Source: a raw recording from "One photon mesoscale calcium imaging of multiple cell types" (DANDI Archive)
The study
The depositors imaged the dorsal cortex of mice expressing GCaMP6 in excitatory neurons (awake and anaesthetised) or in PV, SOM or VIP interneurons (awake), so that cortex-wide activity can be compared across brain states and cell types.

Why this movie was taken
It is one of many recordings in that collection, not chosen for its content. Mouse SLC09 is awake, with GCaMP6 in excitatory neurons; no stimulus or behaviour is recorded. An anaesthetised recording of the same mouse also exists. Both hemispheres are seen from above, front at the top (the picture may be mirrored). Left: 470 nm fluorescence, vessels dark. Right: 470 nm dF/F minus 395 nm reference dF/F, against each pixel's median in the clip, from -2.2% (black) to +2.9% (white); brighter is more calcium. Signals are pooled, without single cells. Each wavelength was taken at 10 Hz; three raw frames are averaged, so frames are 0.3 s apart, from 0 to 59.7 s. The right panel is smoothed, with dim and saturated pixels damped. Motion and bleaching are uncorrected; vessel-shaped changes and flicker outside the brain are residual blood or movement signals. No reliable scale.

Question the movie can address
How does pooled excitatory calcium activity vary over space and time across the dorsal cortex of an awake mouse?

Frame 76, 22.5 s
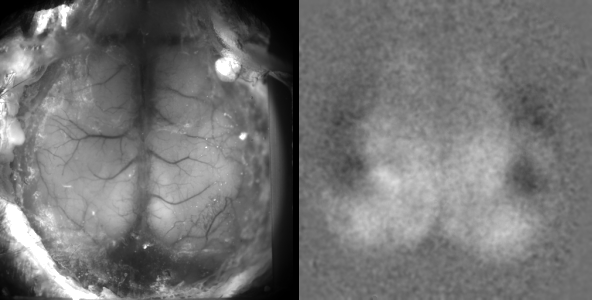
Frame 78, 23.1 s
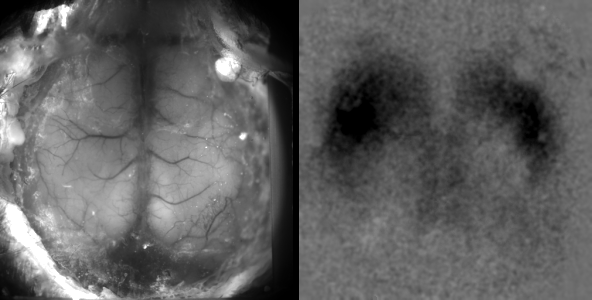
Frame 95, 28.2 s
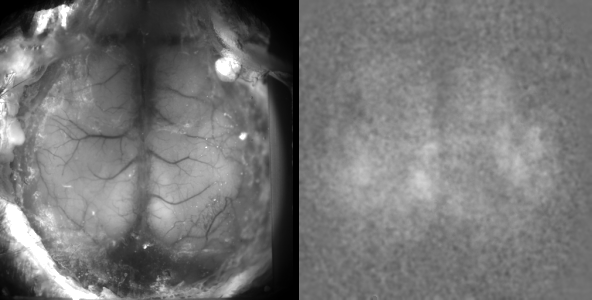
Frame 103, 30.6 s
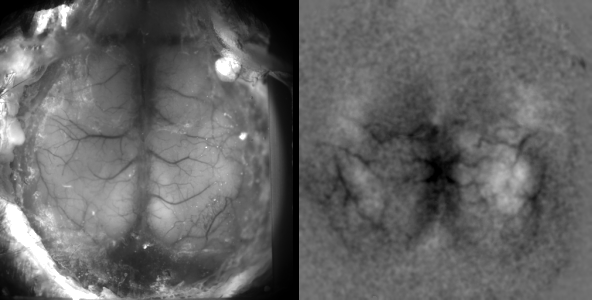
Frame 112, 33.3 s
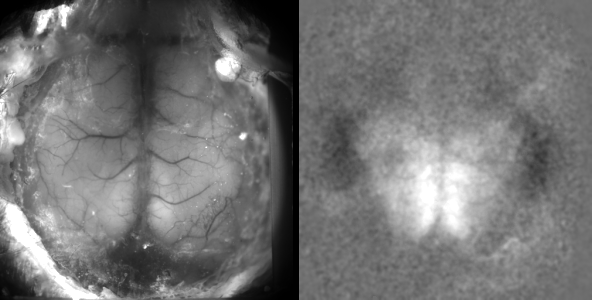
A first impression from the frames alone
The deepest vascular darkening sits on the midline, which was the less active strip, rather than on the most active cortex. Seen in frames: at 28.8 s calcium is highest in paired lateral blocks of parietal, somatosensory and visual cortex, with a dimmer strip along the midline. At 30.6 s the deepest low is a star on that midline, where surface vessels converge, while one lateral patch is still bright between the vessel lines. Established: large veins drain toward the sagittal sinus, and body movement can change venous pressure and cranial blood volume. Inference: this may be downstream venous filling or a movement-driven pressure change, rather than only dilation where neurons were active. That would complicate the notes' simple neurovascular reading. Lost retrosplenial calcium could add to it.

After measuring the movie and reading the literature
Midline dark star: supply arteries plus low calcium
In one awake mouse, a dark star of vessels at the middle of the cortex does not look like blood pooling in draining veins: in 3 of 3 large events the blood signal rose most over the active cortex beside it, along what look like widening arteries, and the midline looked darkest because its calcium signal was lower than its neighbours'.

Two limits come first. Neither vessel oxygenation nor behaviour was recorded, so artery against vein, and neural against movement cause, cannot be settled directly. And the evidence is 3 events in one clip of one mouse; 0 of 5 other movies had a comparable event.

The reader saw a real picture. About two seconds after paired lateral posterior cortex brightened, a dark vessel star appeared on the midline. The reader took it as the deepest vascular darkening and suspected downstream venous filling or a pressure change.

The right panel is a difference, so a low can mean less calcium or leftover blood signal. I rebuilt the 395 nm blood reference from the two panels. This is the reader's own refutation test. At 30.6 s the 395 drop was 4.8-5.0% over the active blocks, 4.1% at the star and 3.0% on the midline. With blocks drawn from each event's own calcium, the blocks dropped more than the midline in 3 of 3 events; with the blocks of the 30.6 s event, the 15 s event was a near tie or reversed. Each drop map fitted its own calcium map best, r -0.83 to -0.88, beyond all 37 non-event windows.

The midline looks darkest because its difference signal was already 2-3 points below the blocks at 29.1 s, and all regions then fell by a similar 1.2-1.5%. Lower than its neighbours is secure; a true fall of retrosplenial calcium is not, since it vanishes when the reference is weighted 1.5-2 times.

The darkening lines are a tree that is faint at rest and enters from the lateral edges and midline, as cerebral artery branches do (established anatomy). In leave-one-out masks it overlaps the static veins no more than chance and darkens 0.66-1.98% beyond nearby tissue, against 0.04-0.29% for veins, in 3 of 3 events. Veins keep a small 470 nm residual at 30.6 s, so a minor venous part remains possible. On the tree 470 changes 1.2-1.3 times as much as 395, so plain subtraction leaves dark arteries: the processing helps make the star.

The three-frame averaging and missing motion correction do not explain it: the shift was under 0.1 pixel and gone by the star frame. Movement may have triggered both signals.

Calcium followed by haemoglobin rises in awake mice is known, as are arterial dilation and residual haemodynamics. Little is new here beyond a warning about reading such stars as venous.

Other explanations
1. Downstream venous filling as the main cause (about 5%). For: the star sits over the sinus; static veins keep a small residual at f103; dark lines in the difference overlap static vessels 24% against 7% by chance. Against: at 395 veins change +0.07, +0.02, -0.05% relative to tissue in the 3 events, and the midline drop is smaller than the blocks in 3 of 3. A minor venous part is not excluded.
2. Movement-driven venous or intracranial pressure change as the main cause (about 8%; not directly testable, no behaviour record). For: largest image shift of the clip at f98-101. Against: anterior cortex barely changes (-0.4% against -5%), the drop starts before the shift (-1% at f97), and f51 repeats with shift of 0.02 px or less. Movement may still have triggered both calcium and dilation.
3. Image-shift artefact (under 2%). Against: shift is 0 at f103 while the tree lasts to about f109.
4. The midline low below baseline is made by the subtraction. Open, about 40%. With 395 weight 1.0, 1.25, 1.5, 2.0 the midline at f103 is -1.38, -0.70, -0.02, +1.33%; at f51 -1.61 to +0.45; at f189 -1.43 to +0.01. Being lower than the blocks survives any weight of 1 or more, because the blocks' 395 drop is larger; an absolute fall in retrosplenial calcium does not. For a real fall: the midline goes low at f98, before the 395 peak, and recovers by f107 while 395 is still low.

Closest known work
Nearest opened: PMC10592480 (passages): awake spontaneous wide-field imaging; neural events are followed by total-haemoglobin rises in almost all regions, with a 1.5 s lag used. Same coupling; no midline star in the passages read.
PMC5003860 (passages): wide-field GCaMP and haemodynamics; arterioles dilate, veins change volume little. Same vessel logic; reflectance, evoked trials.
PMC8802326 (passages): twitches and fidgets drive blood volume; arterial dilation peaks within seconds, veins over tens of seconds. A review.
PMC11931294 (passages): locomotion first lowers total haemoglobin in draining veins near the sinus, opposite to early venous filling; behaviour was tracked there, not here.
PMC12119086 (passages): spatially heterogeneous haemodynamic occlusion of GFP. Same artefact class.
PMC7556878 (abstract only): locomotion causes robust arterial dilation.
Left as new: only this clip's description, that a midline star in a plain 470-395 difference can mislead about where blood rose.

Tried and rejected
My earlier statement that the active blocks stay positive with a 1.25 weight held in only 1 of 3 events (f103 +0.42, +0.82%; f51 -0.22%; f189 near 0) and is withdrawn. A first artery/vein mask from 8 dips, many weak, excluded overlapping pixels and favoured the conclusion; tree maps of weak dips often did not match f103 (r from -0.38 to 0.44; 0.83 and 0.78 only for the two large ones). It was replaced by leave-one-event-out masks. Display damping: negligible. Image shift: rejected. Vein density against the f103 low: r = -0.25, preceding calcium 0.55, rebuilt 395 only 0.07, so the low is not a copy of the blood map. In other movies small dips gave no consistent pattern, and at SLC06 and SLC07's largest dips the calcium map did not predict the drop (r = 0.35, 0.19; SOM09 0.12).

